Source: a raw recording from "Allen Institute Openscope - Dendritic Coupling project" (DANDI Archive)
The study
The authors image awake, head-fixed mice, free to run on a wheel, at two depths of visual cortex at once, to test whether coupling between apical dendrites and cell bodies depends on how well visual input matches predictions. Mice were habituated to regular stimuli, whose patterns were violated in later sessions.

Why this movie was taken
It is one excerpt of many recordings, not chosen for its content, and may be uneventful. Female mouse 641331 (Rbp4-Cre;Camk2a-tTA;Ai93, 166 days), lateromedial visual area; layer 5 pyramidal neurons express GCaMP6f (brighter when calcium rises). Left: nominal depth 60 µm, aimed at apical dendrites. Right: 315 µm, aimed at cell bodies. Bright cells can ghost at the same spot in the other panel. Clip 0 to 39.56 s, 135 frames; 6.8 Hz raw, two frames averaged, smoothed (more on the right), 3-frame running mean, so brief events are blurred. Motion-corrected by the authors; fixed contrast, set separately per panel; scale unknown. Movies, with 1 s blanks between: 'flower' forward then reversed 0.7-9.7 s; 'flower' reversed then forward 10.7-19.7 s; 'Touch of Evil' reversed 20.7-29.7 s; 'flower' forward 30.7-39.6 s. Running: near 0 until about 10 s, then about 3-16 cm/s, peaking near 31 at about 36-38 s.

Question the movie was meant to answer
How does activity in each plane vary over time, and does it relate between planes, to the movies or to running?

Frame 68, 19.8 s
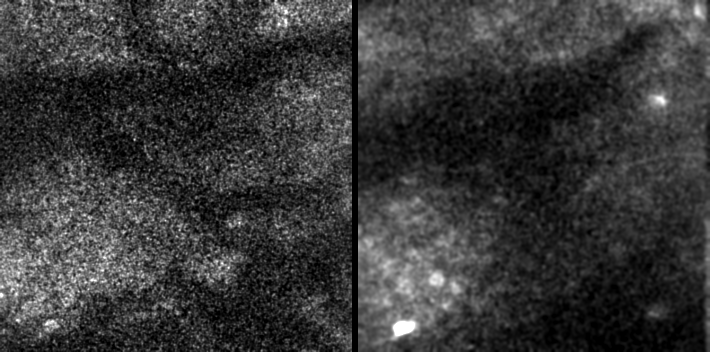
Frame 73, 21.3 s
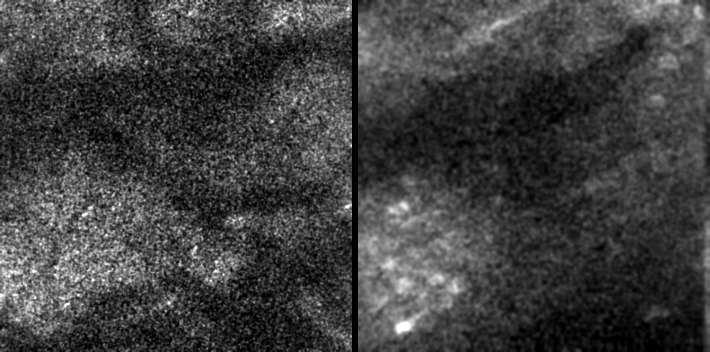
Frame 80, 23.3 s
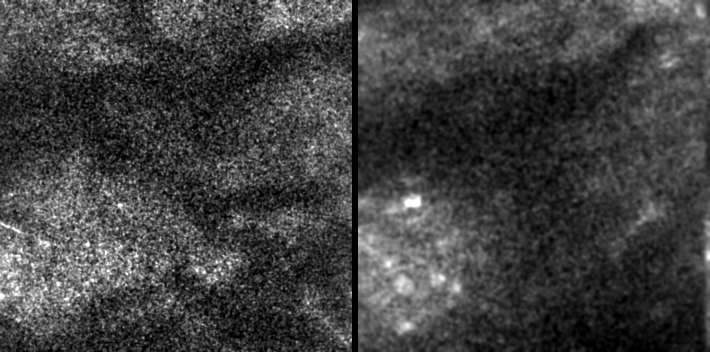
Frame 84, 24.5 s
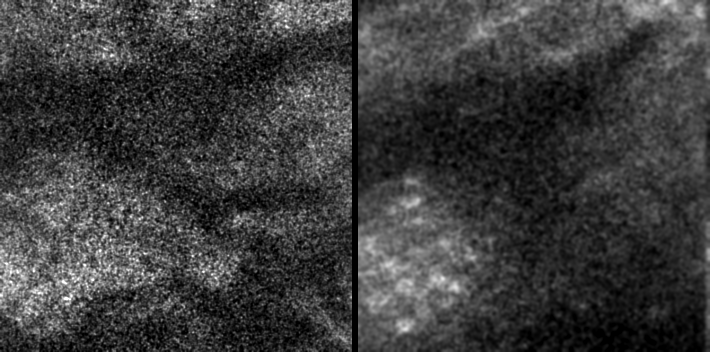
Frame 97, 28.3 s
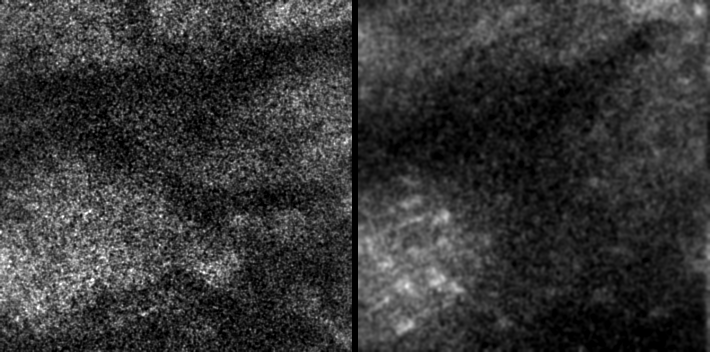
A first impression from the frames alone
Two saturating bouts start at nearly the same phase of two flower movies. Seen: the lower-border element starts its two strongest bouts at about 18.3-18.6 s and 38.4-38.7 s. Flower movies started at 10.7 and 30.7 s, so the onsets fall about 7.6-8.0 s into each, matching to about one displayed frame. From the labels, the second movie is reversed then forward and the fourth is forward. Inference: if each half keeps its own content, both bouts would fall on the same late frames played forward, and no comparable bout occurs in the first flower movie, whose later part is reversed. This would be a scene-locked, possibly direction-dependent response, which my summary missed when it reported no consistent link to movies. Against it: the element also fires more weakly at about 14.2-16.5 s and 36-37.2 s without matching phases, the match was picked after the fact, and running differs between the two bouts.

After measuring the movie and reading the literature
One cell brightens late in two flower films
One deep nerve cell in a mouse's visual cortex brightened strongly about 7.6 s into two of three showings of a flower film, but one cell and one pair of showings cannot tell whether the scene caused it or the timing was a coincidence.

The test that would settle this, many presentations of the same cell aligned to true film frames, cannot be run on these clips. The one substitute, a single forward showing six days earlier, came out against scene-locking, but weakly.

What is seen: one deep cell body fires strongly late in two of three flower presentations. The core rises most steeply 7.60 s into the reversed-then-forward film and 7.68 s into the forward one. The core is clipped white, so I also used edge pixels that never saturate: half-rise 8.15 and 8.03 s. Their rises differ in shape, and their steepest steps do not match. The onsets therefore agree to about one displayed frame, no finer. The surround does not flash with the cell.

What it means is open. Most visual-cortex cells fire in preferred segments of a repeated film (PMC10619982), so scene-locking would be ordinary. In its favour, a second pair of rises also aligns (4.95 and 5.02 s); two such matches arise by chance in 2-14% of draws, depending on threshold. The true alignment is also the best of 30 circular shifts, with and without running removed. Against it, the unsaturated pixels show no such excess of matched steps, the core trace matches itself better at 22.7 s than at 20 s, and the pair was chosen after the fact. Eleven other active cells give 2 matches between these films where 1.8 are expected; among 128 regions, 1 of 8 event pairs matched, and that was this cell.

In rec_15984262, same mouse, registration predicts the cell within about 3 px of a visible body. During forward flower there is no late rise (step -0.3, SD 7.6). The cell is about six times dimmer there, so the expected step is only 0.8-1.6 SD. Gain drift across days is also known (PMC8397750). The later session did not register.

Direction is untested. The only flower film without a bout was shown while the mouse stood still, when the cell was dimmer overall (81 against 108), and running tuning is found in all areas and layers studied, LM and layer 5 included (PMC8967903). The record does not say which frames a half-reversed film shows when. Averaging blurs both onsets alike and cannot make the bouts, but a 40 s excerpt with three flower showings, ending mid-bout, can make a coincidence look like a rule.

Verdict: timing confirmed, cause cannot be told. Coincidence in a frequently active, state-dependent cell about 55%; scene-locked about 35%; forward-only, within that, about 8%.

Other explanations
1. Scene-locked response to late flower frames, about 35%. For: the alignment results above; 97% of visual-cortex units have movie fields in PMC10619982. Against: no late rise at the registered site six days earlier (weak test); chance-level matching in 11 other cells; the record does not say that the frames are the same at these phases.
2. Forward-only response (a subset of rival 1), about 8%. Its one negative is the first flower film, seen while the mouse stood still. No reversed presentation of the same frames during running is identifiable, so the test cannot be run.
3. Running or arousal as the sole trigger, about 8%. For: core mean 81 before 10 s and 108 after; r 0.50 with running. Against: r only 0.14 in unsaturated pixels; first bout during steady 9-14 cm/s, second near a fall from 31 to 6, at 2 s resolution.
4. Artefact, about 2%. Whole-field change is excluded by the ring. Clipping alone does not produce the half-rise match. The two-frame averaging and 3-frame running mean blur both onsets equally, so they cannot make two separate bouts, but they make differences below 0.3 s meaningless. The excerpt can create an apparent pattern: it holds 3 flower presentations out of a session of 26,700 raw frames and truncates the second bout.

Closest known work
PMC10619982 (nearest; passages opened): 97% of LGN and visual-cortex units (V1, AM-PM) fire in particular segments of a repeated film, also when immobile. Same: activity tied to a movie segment. Differs: spikes, many trials, other areas, scrambled rather than reversed film. What would be left as new is only dependence on local playback direction in LM layer 5, which is untested here.
PMC8397750 (passages opened): V1 cells have episodes precise in movie time, with gain drifting over weeks. Same: calcium episodes; gain drift could explain the day-160 negative. Differs: V1, many repeats, no reversal.
PMC8967903 (passages opened): running tuning across areas, including LM and Rbp4 layer 5 cells. Same: area, line, indicator. Differs: population statistics.
PMC10860604 (passages opened): pattern-violation responses in somata and distal apical dendrites. Differs: no natural movies in the passages read.
PMC6974354 (abstract only): V1 layer 5 soma-tuft coupling; does not test movie phase.

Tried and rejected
- Saturation creating the match: half-rise also agrees in unsaturated edge pixels, though their steepest steps do not.
- A shared late-scene response: not found across 128 regions (many are weak peaks) nor in 11 hand-picked cells. Three examples: cell (79,278) at 7.9 s, then 4.1-6.5 s; neighbour (26,330) at 4.1-4.7 s, then 2.4 s; cell (303,100) at 8.8 s, then 5.9 s.
- Finding the cell in rec_15984310: registration inconsistent.
- Another mouse (rec_15984652): deep activity rises from about 5.8 s into 'flower' forward, but also late in the reversed film; one trial each, uninformative here.
- The automatic region for this cell was centred 9 px off because of the saturated plateau; the cell's own tests were redone at the right centre.
- My first draft called the match finer than one frame, understated the second aligned pair and gave the day-160 sensitivity as 1-1.5 SD; a check corrected these.

